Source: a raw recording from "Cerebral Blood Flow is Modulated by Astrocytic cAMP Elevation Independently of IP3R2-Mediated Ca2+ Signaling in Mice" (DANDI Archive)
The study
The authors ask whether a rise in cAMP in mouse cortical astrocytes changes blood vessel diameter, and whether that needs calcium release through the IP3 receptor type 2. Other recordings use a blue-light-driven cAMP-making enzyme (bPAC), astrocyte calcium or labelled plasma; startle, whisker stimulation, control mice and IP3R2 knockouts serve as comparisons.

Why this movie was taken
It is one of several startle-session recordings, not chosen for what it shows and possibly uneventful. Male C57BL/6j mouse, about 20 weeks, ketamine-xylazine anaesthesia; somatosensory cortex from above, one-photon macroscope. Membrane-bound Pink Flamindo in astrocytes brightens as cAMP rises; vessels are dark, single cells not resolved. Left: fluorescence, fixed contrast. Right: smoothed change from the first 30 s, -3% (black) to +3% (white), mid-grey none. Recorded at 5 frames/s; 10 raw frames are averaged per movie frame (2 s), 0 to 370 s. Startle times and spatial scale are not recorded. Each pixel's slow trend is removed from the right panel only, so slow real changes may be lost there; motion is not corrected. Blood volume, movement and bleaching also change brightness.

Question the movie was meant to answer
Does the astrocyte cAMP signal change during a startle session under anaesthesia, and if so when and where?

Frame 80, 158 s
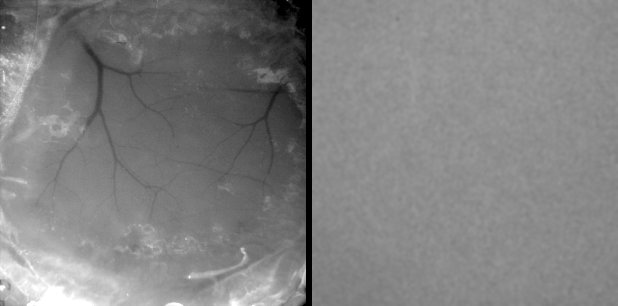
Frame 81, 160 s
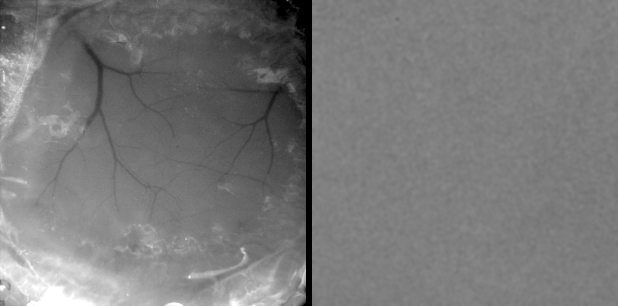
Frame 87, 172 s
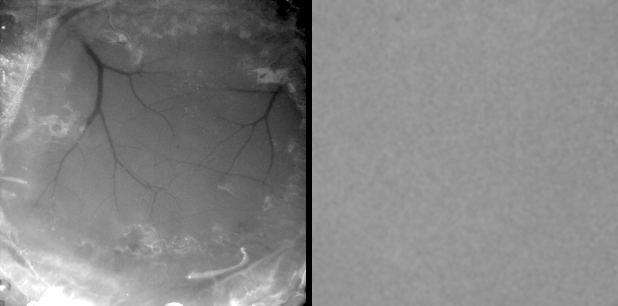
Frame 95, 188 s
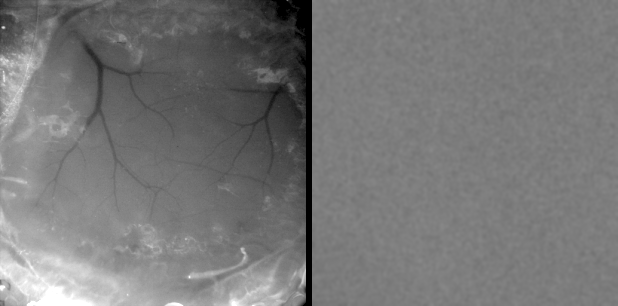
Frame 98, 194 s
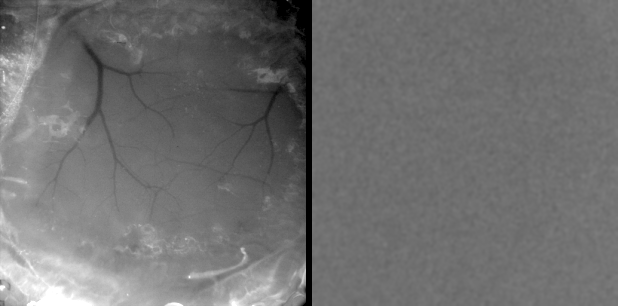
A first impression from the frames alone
Four abrupt brightenings spaced 60 s apart, mostly with a one-frame pulse on the large vessel. Seen: cortex reaches a local peak at 158, 218, 278 and 338 s. The steps at 158, 218 and 338 s take one 2 s frame; 278 s ends a roughly 6 s climb. The large vessel's trace appears at 158 s and is gone at 160 s, is clear at 278 s but absent at 280 s, and is strong at 338 s and largely gone at 340 s. At 218 s it is only near noise, but half of the tissue gain is lost by 220 s. The rim gains only half or less of the cortical rise at 158, 278 and about half at 338 s, but nearly all at 218 s. The notes treat these as unrelated swings. Inference: a regular 60 s spacing could mark repeated startle stimuli, evoking a brief blood-pressure, breathing or reflex-movement event without lasting cAMP, or could be a stimulus or equipment artefact. Against it: the spacing was picked afterwards from many swings, and steps at 30, 172 and 298 s do not fit. Earlier points in the series (38 and 98 s) are only weakly matched: the vessel trace is clear at 36 s and the field returns to baseline at 96 s.

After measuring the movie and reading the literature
A one-minute beat of cortical brightening, three mice
In three anaesthetised mice filmed in startle sessions the cortex tended to brighten slightly at the same moments, once a minute from 38 s (16 of 18 times); a timed startle cue causing a brief blood-related change is the likeliest reason, but the cause was not tested.

Untested first: no stimulus log, raw 5 frames/s data or inert-fluorophore control exists here, so what the clock is and why the cortex brightens are inferences. What can be tested is the timing.

The first reader suspected that four brightenings 60 s apart marked repeated startle cues, and worried that the spacing was picked afterwards. Within this movie that worry stands: any-phase p is 0.27, and by tissue-minus-rim 60 s is only the 5th or 6th best period. Two further startle recordings from other mice supply the independent test. With period and phase fixed from the main movie, they brighten at the same clock times (p = 0.0002 together; 0.003-0.03 singly). Across three mice, 16 of 18 nominal times show a tissue rise and 17 of 18 a cortex-minus-rim rise; only 14 of 18 have a one-frame peak. A three-mouse comb stands out only at 38 s and its neighbouring frames. In one mouse alone (16130205) the period can rank as low as 29th of 1,785, and pulses of equal size occur off the series in 5-13% of frames, so no single event identifies a cue. In three non-startle movies, which include one series time each, none brightened there; that is weak evidence.

Averaging to 2 s and detrending cannot create shared clock times, and the change is present in the untouched left panel. Averaging does hide onset shape and any twitch.

The change is small (mean step 0.23-0.35%) and cortex-weighted. Event maps resemble other cortical swings rather than lamp steps. Lamp drift probably explains the 172 s step, but rim ratio cannot separate 298 s (0.85) from the event at 278 s (0.83). Large vessels take part inconsistently: brighter in this mouse at 4 of 6 times, lower than tissue 2 s later in another (6 of 6), unclear in the third. A known light leak treats vessels and tissue alike.

Published Pink Flamindo responses need more than 10 s of noradrenergic stimulation, and an air puff gave no significant cAMP rise in awake mice. Activity-blind GFP brightens about 1% at locomotion onset through vasoconstriction, the nearest known result. A brief blood-related change after a timed cue is the best reading (about 60%); a stimulus-clocked artefact (18%) and hidden movement (10%) remain, and falling vessel sharpness in this movie favours neither securely. The source paper could not be read. The practical result is that probable cue times can be recovered to about 2 s by pooling these three recordings, and that frames just after each cue should not be read as cAMP.

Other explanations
1. Stimulus-clocked equipment artefact (light from the startle device, lamp or electrical glitch): about 18%. For: clock timing; larger percentage change where baseline is dim; a known leak has a similar falloff (9.2 to 6.9%), so that test did not discriminate. Against: the known leak is equal on vessels and tissue (7.16 v 7.09%), events are not; no brightening at 98 s in 0 of 3 non-startle movies (weak).
2. Reflex movement or focus: about 10%. For: startle moves the body; vessel sharpness falls in main. Against: no shift, no consistent Laplacian or gradient term. A sub-second twitch inside 2 s averages is not excluded.
3. Fast astrocyte cAMP change: about 6%. Against: fast decay in main, slow published kinetics, vessel trunk involvement.
4. Chance choice of 60 s: about 3% after two further mice, but not dismissible from the main movie alone (p = 0.27).
The remaining few per cent: a clocked cue other than startle, or a different neural or metabolic light change.

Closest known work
Nearest: PMC12119086 (passages opened). GFP, blind to activity, changes about 1% with behaviour because of blood, sometimes in vessel-shaped patterns, similar in widefield. Same: small brightening with vessel detail. Differs: awake, locomotion or visual stimuli, GFP. 
PMC6981284 (passages opened): Pink Flamindo in cortical astrocytes; a 10 s air puff in awake mice gives calcium but no significant cAMP rise. Same: sensor and startle. Differs: awake, two-photon; no vessel-linked brightening in passages read.
PMC10487464 (passages opened): thinned-skull macroscope, awake; arteriole change to light attributed conceivably to startle. Differs: plasma label, dilation.
PMC5544736 (abstract only): the sensor.
Left as new: only the instance, a 60 s clocked brightening in three Pink Flamindo startle recordings under ketamine-xylazine, and recovery of probable cue times missing from the archive.

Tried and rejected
Movement and focus: no consistent effect, twitch not excluded. Scaled rim regression: weakens main to rank 5 of 30; I take this as over-subtraction because the rim carries part of the signal, but it counts against main alone. Lamp flicker as sole cause: disfavoured by ratios and maps. Light leak: baseline-brightness test did not discriminate, vessel test did. Non-startle negative check: 0 of 3 bright at 98 s, weak. Not possible here: raw 5 frames/s folding, stimulus log, vessel width, inert-sensor control.

